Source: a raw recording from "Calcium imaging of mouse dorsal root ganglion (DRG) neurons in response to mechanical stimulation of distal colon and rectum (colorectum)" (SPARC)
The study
The authors record calcium responses of DRG neurons to mechanical and chemical stimulation of the attached colorectum, to characterise chemosensitive afferents and map where they lie in thoracolumbar and lumbosacral ganglia.

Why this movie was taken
It is one of many recordings, covering different ganglia, mice and stimuli; nobody chose it for what it shows. It films an S1 ganglion, ex vivo and still connected to the colorectum, from mouse 20200414 (female, 17.5 weeks, zymosan group). VGLUT2 sensory neurons express GCaMP6f, brighter when calcium rises. Only a small share of a ganglion's neurons serve the colon. The stimulus, inferred from the file name, is probably graded distension (15 to 60 mmHg); onset times are not recorded. Top panel: widefield fluorescence, reduced in size. Bottom panel: the same field aligned, each spot's rise over its baseline relative to its surroundings (black none, white 4%), lightly smoothed. It hides field-wide changes; focus shifts, movement or debris can light it up, and rings or crescents are probably dust. 175 frames (1 in 12 of 2100) over about 35 s, timed from this mouse's other recordings; brief events can be missed. Scale not recorded.

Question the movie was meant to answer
Do any neurons in this ganglion change calcium during the recording, and if so which, when and for how long?

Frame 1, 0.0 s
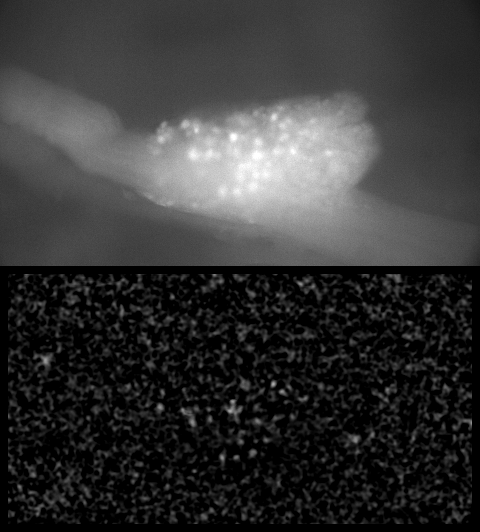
This S1 dorsal root ganglion houses the cell bodies of sensory neurons, each with a single axon that splits into a branch toward the periphery and one toward the spinal cord. Colonic afferents at this level typically reach the colorectum through the pelvic nerve. When the wall stretches, mechanically gated channels depolarise their endings. The resulting spikes also invade the soma, where voltage-gated channels admit calcium and GCaMP6f brightens within a fraction of a second, then fades more slowly as calcium is cleared. The likely graded distension asks which of these somata are wired to the colon, and at what stretch. Zymosan is used elsewhere to sensitise such afferents, but one recording cannot show that here.

The ganglion now looks largely quiet. Dozens of rounded somata stand out in the swelling between its nerve trunks, but their unequal brightness probably reflects reporter expression, depth and resting calcium more than firing. A few bright somata in the middle of the ganglion coincide with weak rises in the relative-change map, well below its 4% ceiling. These could be slightly raised calcium, but early bleaching or small tissue shifts would also favour bright cells, so no neuron can yet be called active.

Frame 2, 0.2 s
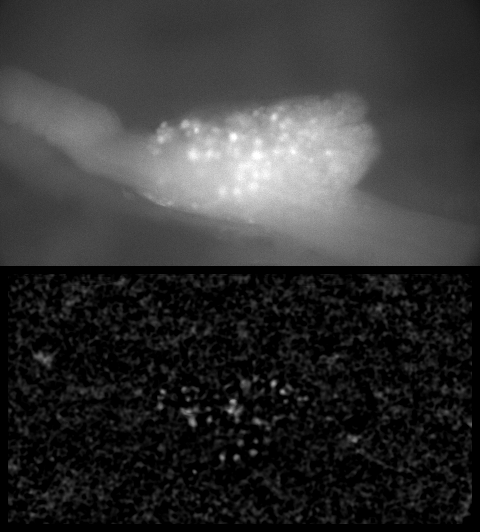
No neuron has clearly begun to respond. The same central somata still carry weak signal, and a dozen or more bright somata across the ganglion now show it too, mostly because the map's background noise has dropped while the rises themselves stay well below the 4% ceiling.

The pattern argues against a colonic volley. Only a small share of S1 neurons serve the colon, so distension should pick out scattered cells, whatever their resting brightness. Here the signal favours the brightest somata together, and it also marks a patch on one nerve trunk, where no somata stand out, and a faint line along the edge of the other trunk. A slight tissue or focus shift would do this, as would bleaching from a brighter start. Slightly raised calcium in some of these cells remains possible; a steady decline shared by all of them would favour bleaching, whereas a separate time course in one soma would point to firing.

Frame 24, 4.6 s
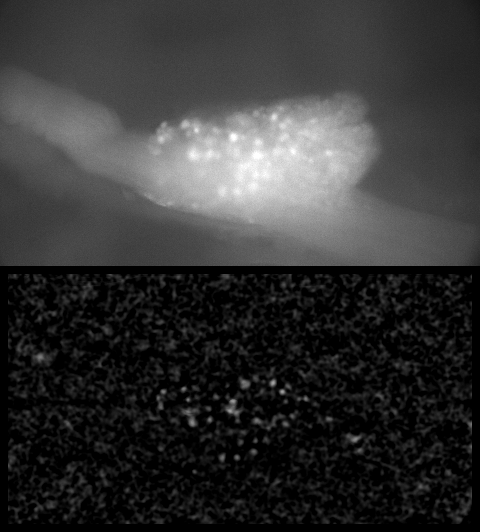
The ganglion stays almost quiet, but one cell may begin a calcium response of its own as this interval ends. By 4.6 s a small soma-sized spot starts to brighten between the bright central group and the ganglion's far end, where no bright cell body stands out. It was absent until about 4.2 s, and it rises while its neighbours stay level, as calcium entering one spiking neuron would make it do. It is still faint, so the next frames must decide.

The other somata keep the same weak rises. That steadiness matters because GCaMP6f signal from a brief burst of spikes usually fades within a second or so. A level held this long would need continuous firing or a lasting calcium elevation in many somata at once, and the patch on the nerve trunk, where no somata stand out, persists alongside them. A small offset from baseline, through tissue position, focus or slow bleaching, remains likelier. The tissue has not moved, so nothing yet suggests that distension has begun.

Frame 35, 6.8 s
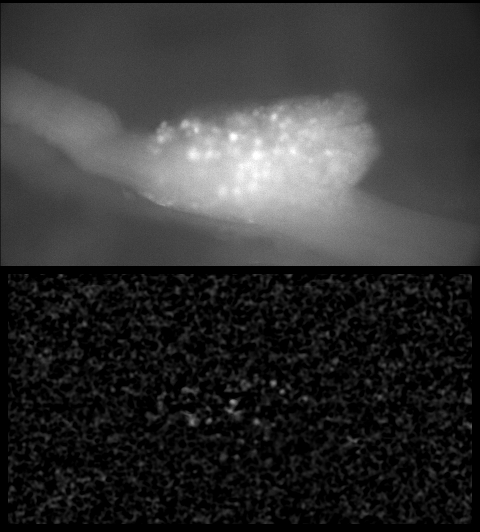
One neuron gives a brief calcium transient of its own, and then the whole ganglion is pulled. The soma that began to brighten near 4.6 s peaks at 4.8 s, roughly 1% above its surroundings, and is back to its resting level by about 5.2 to 5.6 s. A rise and fall within a second, confined to one cell while its neighbours and the trunk stay level, suits a few spikes; in this kind of preparation GCaMP6f can resolve single ones (PMC6513768). It comes almost 2 s before the tissue first moves, so it is probably spontaneous rather than evoked by stretch, and the cell need not serve the colon. It is small, and noise is not fully excluded.

The shared weak rises hold until 6.4 s, then drop together by 6.8 s, nearly vanishing in the lower-middle somata and on the nerve trunk. Calcium clearance would hardly end in many somata and in the trunk at once. An empty strip opens along the image edges from 6.6 s and the somata soften slightly, so the tissue moved and probably shifted focus. That supports the positional explanation for the earlier rises. Distension or contraction of the attached colorectum could have tugged the ganglion, but so could handling or bath flow.

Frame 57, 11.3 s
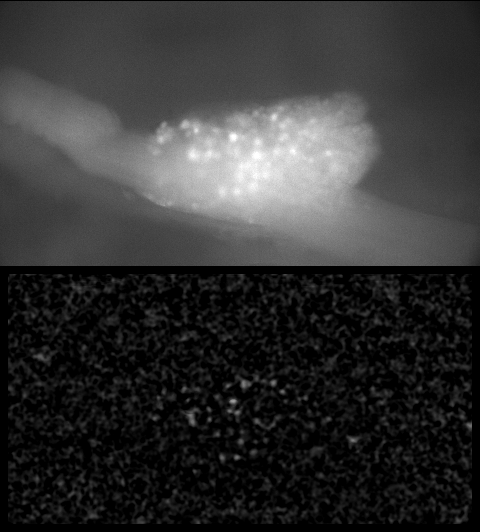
The ganglion shifts back rather than responding: no soma starts a calcium transient of its own. From 6.8 to 10.5 s the central and upper somata keep only weak rises, faintest around 9.9 to 10.5 s. By 11.3 s the group in the lower middle of the ganglion, nearly lost at 6.8 s, is faintly raised again, along with a small patch on the nerve trunk, while the empty strip along the top and left of the image has narrowed or gone.

Somata and trunk thus recover together as the tissue appears to return toward its earlier position, which strengthens the positional explanation. A firing neuron would not be expected to share its timing with the trunk. Some of the central signal also forms crescents around a dark centre rather than filling a soma, so it is probably dust or misalignment. The movement could come from the colorectum relaxing or from the bath, and a response smaller than these offsets could still be hidden.

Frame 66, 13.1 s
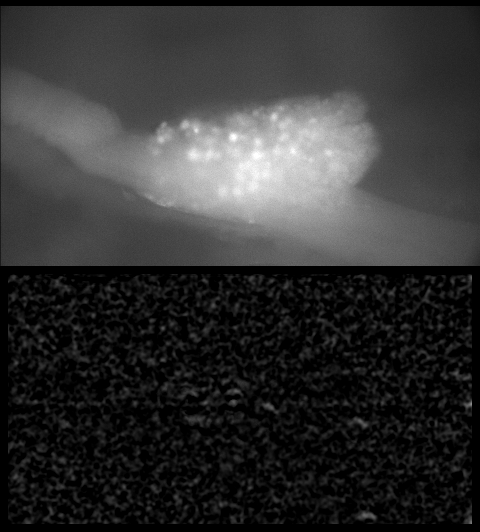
The ganglion is displaced a second time, and again no neuron breaks away with a calcium response of its own. Until 12.5 s the tissue stays near its earlier position: the scattered somata and the nerve-trunk patch hold their weak rises, slightly stronger around 11.7 to 11.9 s. By 12.9 s most have faded together, and by 13.1 s the soma-shaped spots are almost gone, leaving faint sideways streaks and arcs where bright cells lie. The empty strip along the top of the image reopens to about one and a half times its width during the first pull, and the somata lose more contrast than they did then.

Arcs like these are expected when a bright soma no longer matches its baseline image, so they are not calcium filling a cell. The loss again spans somata and trunk, like the 6.8 s step but stronger. A second, larger pull could mean a larger load on the nerve, as stepped colorectal distension would give, though contraction, bath or handling movement could look the same. Small calcium responses could be masked during the shift.

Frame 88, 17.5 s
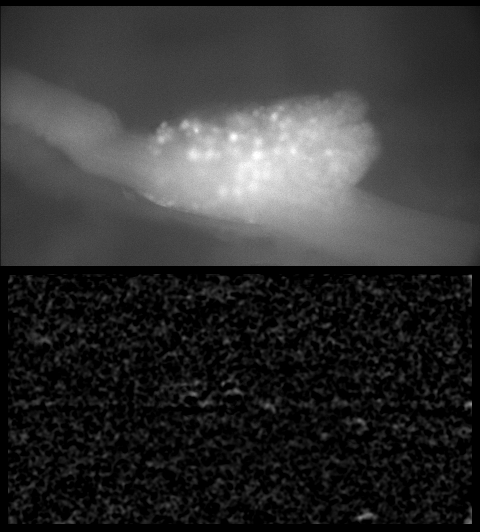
The ganglion stays in its displaced position, and no neuron starts a calcium response over these 4.4 s. The soma-shaped rises lost by 13.1 s do not return. Only faint arcs persist around a few bright upper and central somata, flickering without any steady climb or decay. A weak patch at the edge of one nerve trunk appears from 13.9 s, becomes a crescent at 16.7 s and fades by 17.5 s. It lies away from the somata, so shifted tissue edge or dust is likelier than firing. A straight line crossing even the empty background is a camera pattern, not an axon.

The lasting offset suggests the tissue is being held or has settled, rather than twitching briefly. A maintained distension step could do that, but low-threshold colonic afferents usually fire most at the onset of stretch, and no soma visibly did. Colonic neurons may be absent from this focal plane, below threshold, or hidden by the shift.

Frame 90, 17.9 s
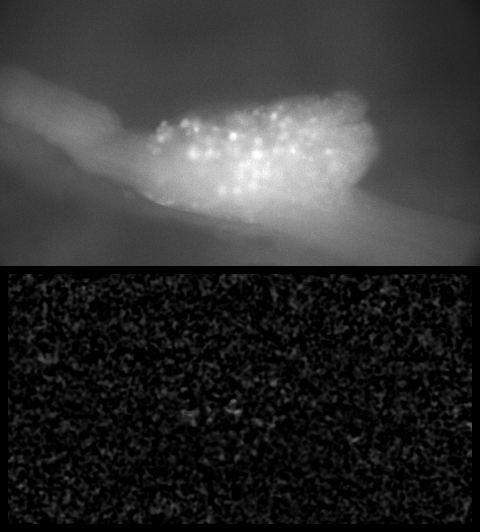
The ganglion slips back toward its earlier position, and no neuron starts a convincing calcium response. From 17.5 to 17.7 s the faint arcs around the bright central and upper somata only weaken. By 17.9 s those arcs lie along the opposite edge of the same somata, and the empty strip along the top of the realigned image has closed. Calcium entering a firing soma should brighten the whole cell body, so arcs that switch sides with the tissue mark misalignment or dust. The crescent-shaped patch at the nerve-trunk edge disappears in the same step, which further supports that reading.

Two somata in the lower middle of the ganglion may be faintly raised again, as after the return at 11.3 s, but barely above the noise. The displacement thus lasted about 5 s before reversing, so the tissue had not settled permanently. A relaxing colorectum or the end of a distension step could release the nerve like this, though bath movement remains possible.

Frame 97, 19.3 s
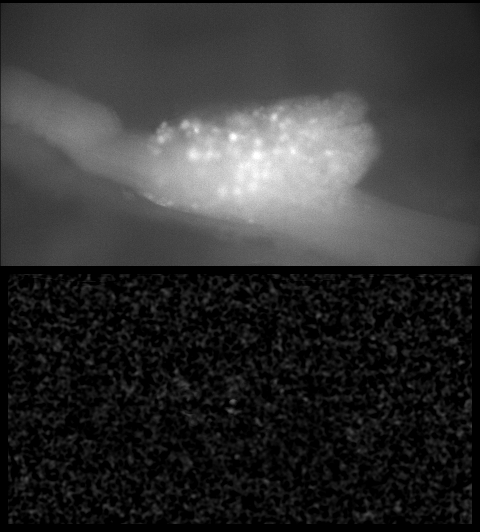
The ganglion completes another return and is displaced a third time, without any soma giving a calcium response of its own. From 18.1 s the scattered somata rise together, along with the nerve-trunk patch and a small streak at the other trunk's edge. They hold with little change to 18.9 s, weaken slightly at 19.1 s and are nearly all lost by 19.3 s, as the empty strip reopens. The roughly one-second rise could resemble a brief burst, but its shared timing with trunk and movement argues otherwise. Only a small remnant persists at one bright central soma.

The pulls now begin near 6.6, 12.9 and 19.3 s, with about 1.3 s near the baseline position after each of the last two returns. So even a spacing points to an externally timed drive. Graded distension in this type of preparation has been delivered by computer-controlled valves as 5 s pressure steps (PMC6513768), which would give this pattern. Spontaneous colorectal contraction or bath movement would be less likely to keep such time, though pressure is not recorded here.

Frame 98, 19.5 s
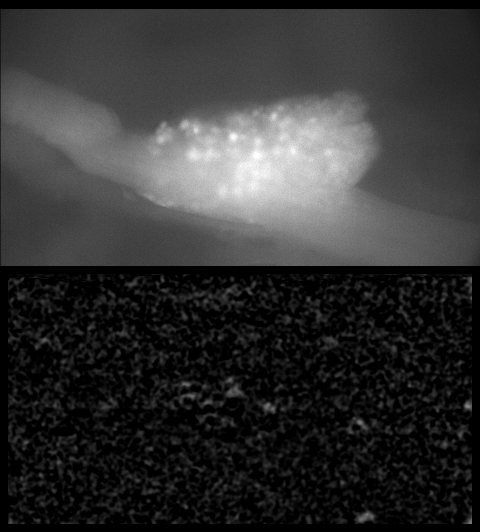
The ganglion is pulled further from its baseline position, and no neuron shows a convincing calcium response. The empty strip along the top of the realigned image roughly triples in width between 19.3 and 19.5 s, so the third displacement is still growing. Somata in the lower middle look softer, perhaps because they are moving during exposure or leaving the focal plane.

Short arcs now curve beside several bright upper and central somata, and a compact patch lies just off one central soma, not filling it. Calcium entering through voltage-gated channels should brighten the whole cell body, so misalignment explains these better. Small patches also appear near the ganglion's far end, low on the nerve trunk and in empty background, where no soma could fire; dust shifted by the realignment probably causes several of them. A weak response beneath these arcs cannot be excluded, but it would have to outlast the displacement to be recognised.

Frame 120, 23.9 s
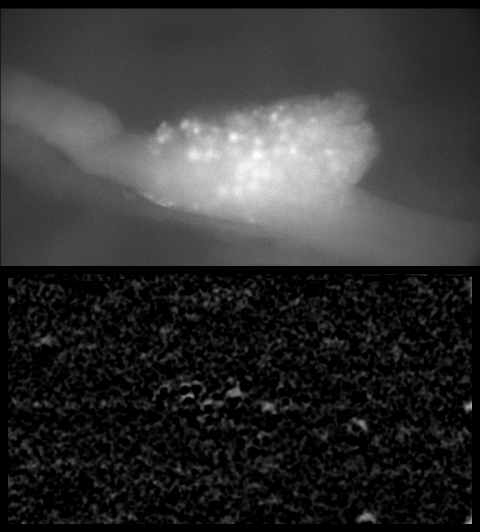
The ganglion is held in its third displaced position, and no soma gives a calcium response of its own. The arcs around the bright upper and central somata sharpen by 20.3 s, then change little until they weaken slightly by 23.9 s. Several curve both above and below the same dark centre, so those cell bodies look dimmer than baseline with brighter rims, the opposite of calcium filling a soma; displacement with some defocus explains this. A small patch at the nerve trunk's upper edge strengthens alongside them, where no somata stand out.

The tissue has now been held for over 4 s, like the two earlier displaced phases, and each shift has been larger than the one before, with the empty strip about 40% wider than in the second. Equal holds of growing size are what rising distension steps would give if the stretched colorectum tugs the ganglion through its nerve, though pressure is not recorded. If so, any colonic neurons here are silent, out of focus or masked.

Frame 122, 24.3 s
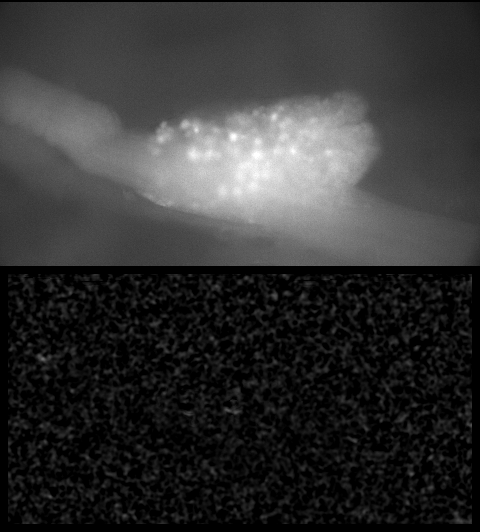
The ganglion is released from its third displacement, and no soma shows a calcium response during the release. At 24.1 s the arcs around the bright central and upper somata are only slightly weaker. By 24.3 s they are nearly gone, the somata look crisper and most of the empty strip has closed. The patches beside the central soma, at the ganglion's far end and low on the trunk vanish in the same step. Calcium clearance would dim firing somata individually and would not erase trunk and background patches with them. A thin line remains along the opposite edge of one central soma, as at the 17.9 s return, so the tissue is probably still slightly offset.

This hold lasted about 5 s, and the last two returns fall about 6.4 s apart. Repeated short distensions with deflation between them would fit, as would a cyclic bath or gut movement. Another pull near 25.7 s would extend the rhythm but not separate them. No response outlasting the hold is visible so far.

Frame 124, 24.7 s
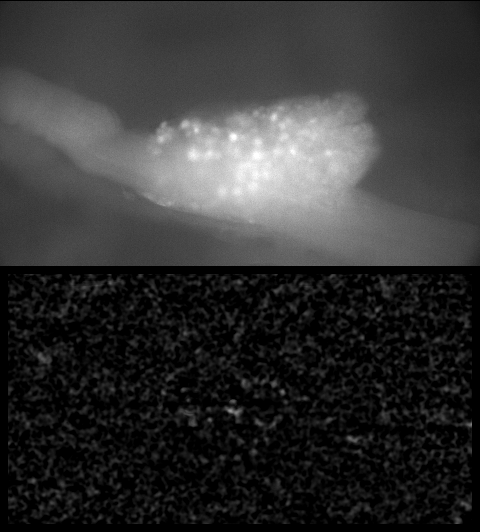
The ganglion finishes most of its slide back toward its baseline position, and its somata brighten weakly together, not as individual calcium responses. By 24.5 s several upper and central somata have regained faint rises, along with the streak where the ganglion meets the other nerve trunk, while the patch on the first trunk persists. All then hold with little change to 24.7 s. A thin remnant of the empty strip stays open, about a seventh of its width during the hold, so the return is incomplete.

A rise within about 0.2 s is fast enough for GCaMP6f after a spike burst, and a volley on release of stretch is conceivable. But it would not include trunk regions without visible somata, and much the same set rose after the 17.9 s return. The strongest central signal and a curved one nearby still follow the edges of cell bodies, so misalignment remains likely. The lower-middle somata have barely recovered, as expected if the tissue has not come back to exactly the same position or focus.

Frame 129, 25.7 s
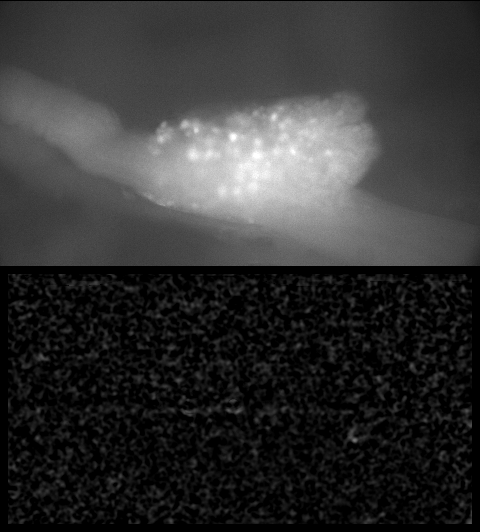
The ganglion rests after its third release, and again no soma gives a calcium response of its own. Through 25.5 s the central and upper somata keep nearly the same weak contrast, and the signals that stand out most are crescents along the rims of cell bodies rather than filled somata. At 25.7 s the relative-change map dims almost everywhere, with thin arcs left at two central somata and a streak where the ganglion meets the other trunk. The fluorescence image shows no matching loss: the somata are as sharp and as bright as before and the tissue has not shifted. The dimming is therefore probably the map's smoothing in time reaching into a change still to come, not calcium falling.

Earlier pulls began near 6.6, 12.9 and 19.3 s, about 6.4 s apart, and each was held for about 5 s. Another is due now. A larger displacement would favour pressure steps rising from 15 to 60 mmHg, though not prove it. No soma has stayed bright after a release, as a strong burst during the hold might leave it.

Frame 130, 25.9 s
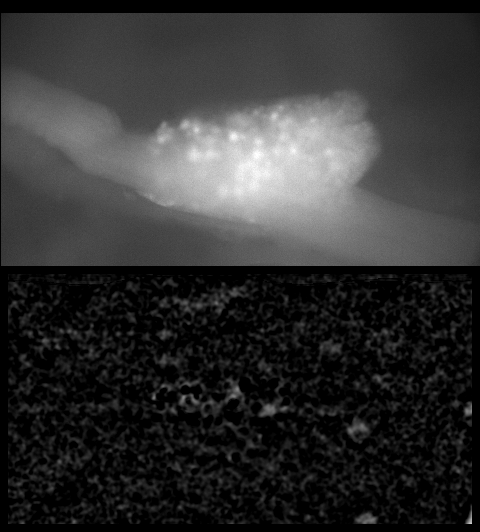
The fourth pull moves the ganglion abruptly within 0.2 s, and no soma gives a calcium response of its own. A broad empty strip opens along the top of the realigned image while somata across the ganglion blur. Many of them now read darker than their baseline, with faint signal in the gaps and rims between them. Defocus or motion during exposure would spread light from bright cell bodies into their surroundings this way, whereas calcium entry should brighten the soma itself.

A compact patch between central somata could pass for a responding cell, but similar patches reappear at the ganglion's far end, low on the trunk and in empty background, much as at 19.5 s. Dust displaced by the realignment is therefore likelier. The widespread softening hints at a strong pull, which would suit rising distension steps, but it may be only a passing blur. With so many somata dimmed, a small response could be hidden until the tissue returns.

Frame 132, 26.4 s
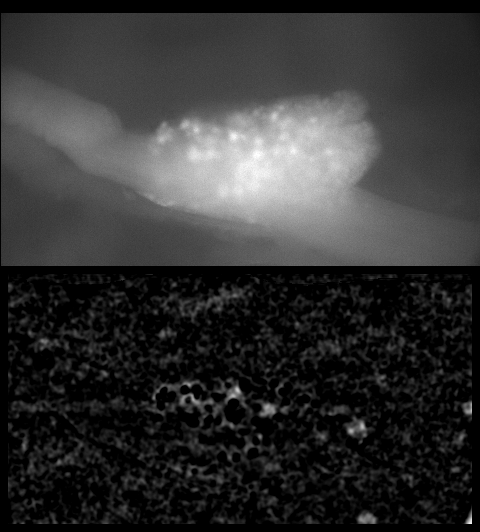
The ganglion is held in its fourth displaced position, and no soma gives a calcium response of its own. In the fluorescence image, most of the bright somata's loss of contrast was already present at 25.9 s and changes little to 26.4 s; the relative-change map, which is smoothed in time, shows it more fully by 26.1 s, with the broadest dark area over a central soma and slightly brighter rims and gaps. The somata stay soft, which makes a passing motion blur, which I allowed at 25.9 s, less likely than a lasting change of focus.

A real fall in calcium is a poor alternative, since resting calcium is usually low and so many neurons would hardly lose it together within 0.2 s. The compact patches between central somata and at the far end strengthen in step with those low on the trunk and in empty background, so dust still explains them best. This dimming is more widespread than in the third hold, so the pull is probably stronger, which would suit rising distension. Weak responses would be hidden beneath it.

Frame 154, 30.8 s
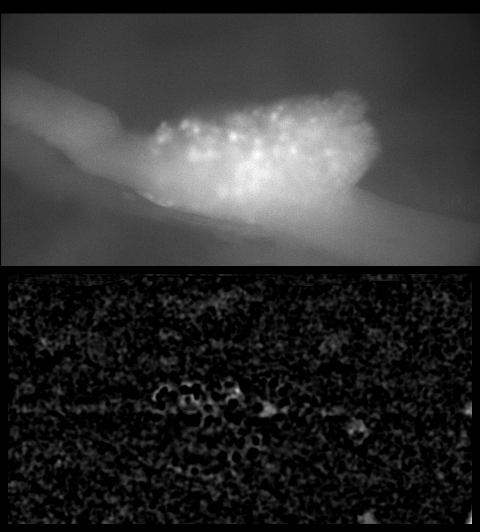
The ganglion is held in its fourth displaced position throughout this interval, with no soma giving a calcium response of its own. From 26.4 to 30.0 s the dimmed central and upper somata and their brighter rims keep almost the same pattern. Somatic GCaMP6f signals would be expected to build or fade over several seconds as firing adapts and calcium is cleared, so this flat pattern supports a held change of focus and rules out the passing blur I considered at 25.9 s.

By 30.8 s the relative-change map weakens: the dark area over the central soma shrinks and the rims fade. The fluorescence image shows no such recovery, since the somata are as soft as before and the tissue is as far displaced. The map's smoothing in time probably explains the weakening, so it marks neither a return of calcium nor a slow release. The hold has now lasted about 5 s, as in earlier cycles, and weak responses could still be masked.

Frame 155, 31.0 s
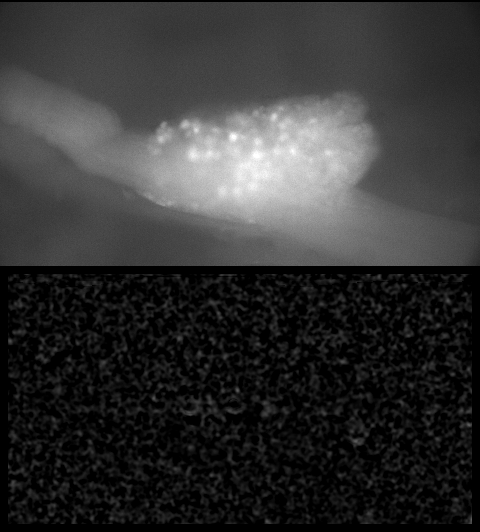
The ganglion is released from its fourth displacement, and no soma emerges with a calcium response of its own. Between 30.8 and 31.0 s the somata regain sharp outlines, most of the empty strip closes, and the dimmed cell bodies, their brighter rims and the dust-like patches all sink almost into the noise. So many neurons would hardly restore their calcium together within 0.2 s, so this recovery confirms that the dimming came from position and focus. Faint arcs under two bright somata show that the tissue is still slightly offset.

The release also lifts much of the masking. A neuron firing strongly until the end of the hold should still be bright, because GCaMP6f takes longer than this to fade, yet none is. A brief burst at the start of the hold could have decayed unseen. The hold again lasted about 5 s and ended about 6.6 s after the previous release, so the rhythm continues, whether from distension steps or another cyclic drive.

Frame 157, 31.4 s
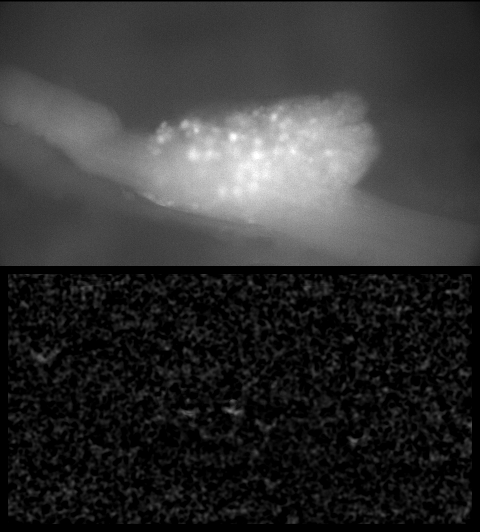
The ganglion settles close to its baseline position after the fourth release, and still no soma gives a calcium response of its own. From 31.2 s a thin remnant of the empty strip stays open, so the tissue has not come all the way back, and short arcs sharpen at the edges of two bright central somata. The nerve-trunk patch reappears with them, while the one where the ganglion meets the other trunk persists. All hold nearly unchanged to 31.4 s. Thin arcs that rise with trunk regions lacking visible somata fit residual misalignment better than calcium entering a cell body.

Most upper and lower-middle somata stay at the noise level, unlike the broader shared rise after the 17.9 s return and the partial one at 24.5 s. Overall fluorescence has fallen only about 1% since the start, whereas the fine contrast of the somata is down by about 5 to 10%, so incomplete recovery of focus explains the weakening from one return to the next better than bleaching or neurons falling silent. This clearer view shows no calcium signal outlasting the fourth hold, though brief or out-of-focus responses remain possible.

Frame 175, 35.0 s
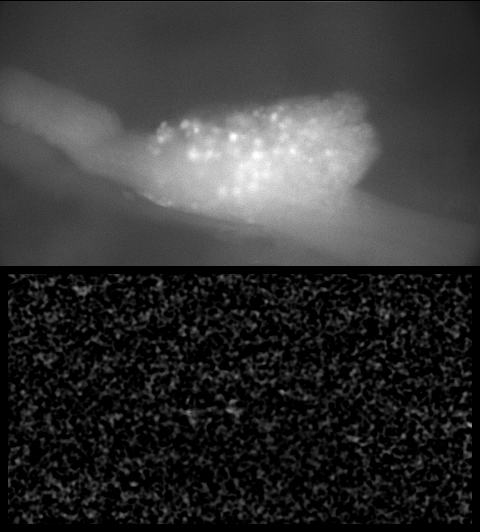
The ganglion rests near its baseline position to the end, and no soma starts a calcium response. A fifth pull was due near 32.3 s if the rhythm had continued, but none comes. The arcs under two central somata hold without the steady decay expected of cleared calcium, so they still fit residual misalignment. By 35.0 s they and the trunk patches stand out less, mainly because map noise rises in this last frame.

The pulls are therefore a finite series of four, each held for about 5 s and each larger than the last. Graded distension in this kind of preparation is given as 5 s steps of 15, 30, 45 and 60 mmHg (PMC6513768), and another distension recording of this same ganglion shows four pulls with nearly the same timing and sizes. Repetition that exact makes a spontaneous gut contraction or bath movement unlikely, so distension steps tugging the nerve are the probable cause, though pressure itself is not recorded.

If so, no neuron here visibly followed the distension. In earlier work only about 8% of responsive lumbosacral colorectal neurons lay in S1 (PMC6513768). Colonic neurons may be absent from this focal plane, too weak, or masked during the holds, so this does not show that the ganglion lacks them.

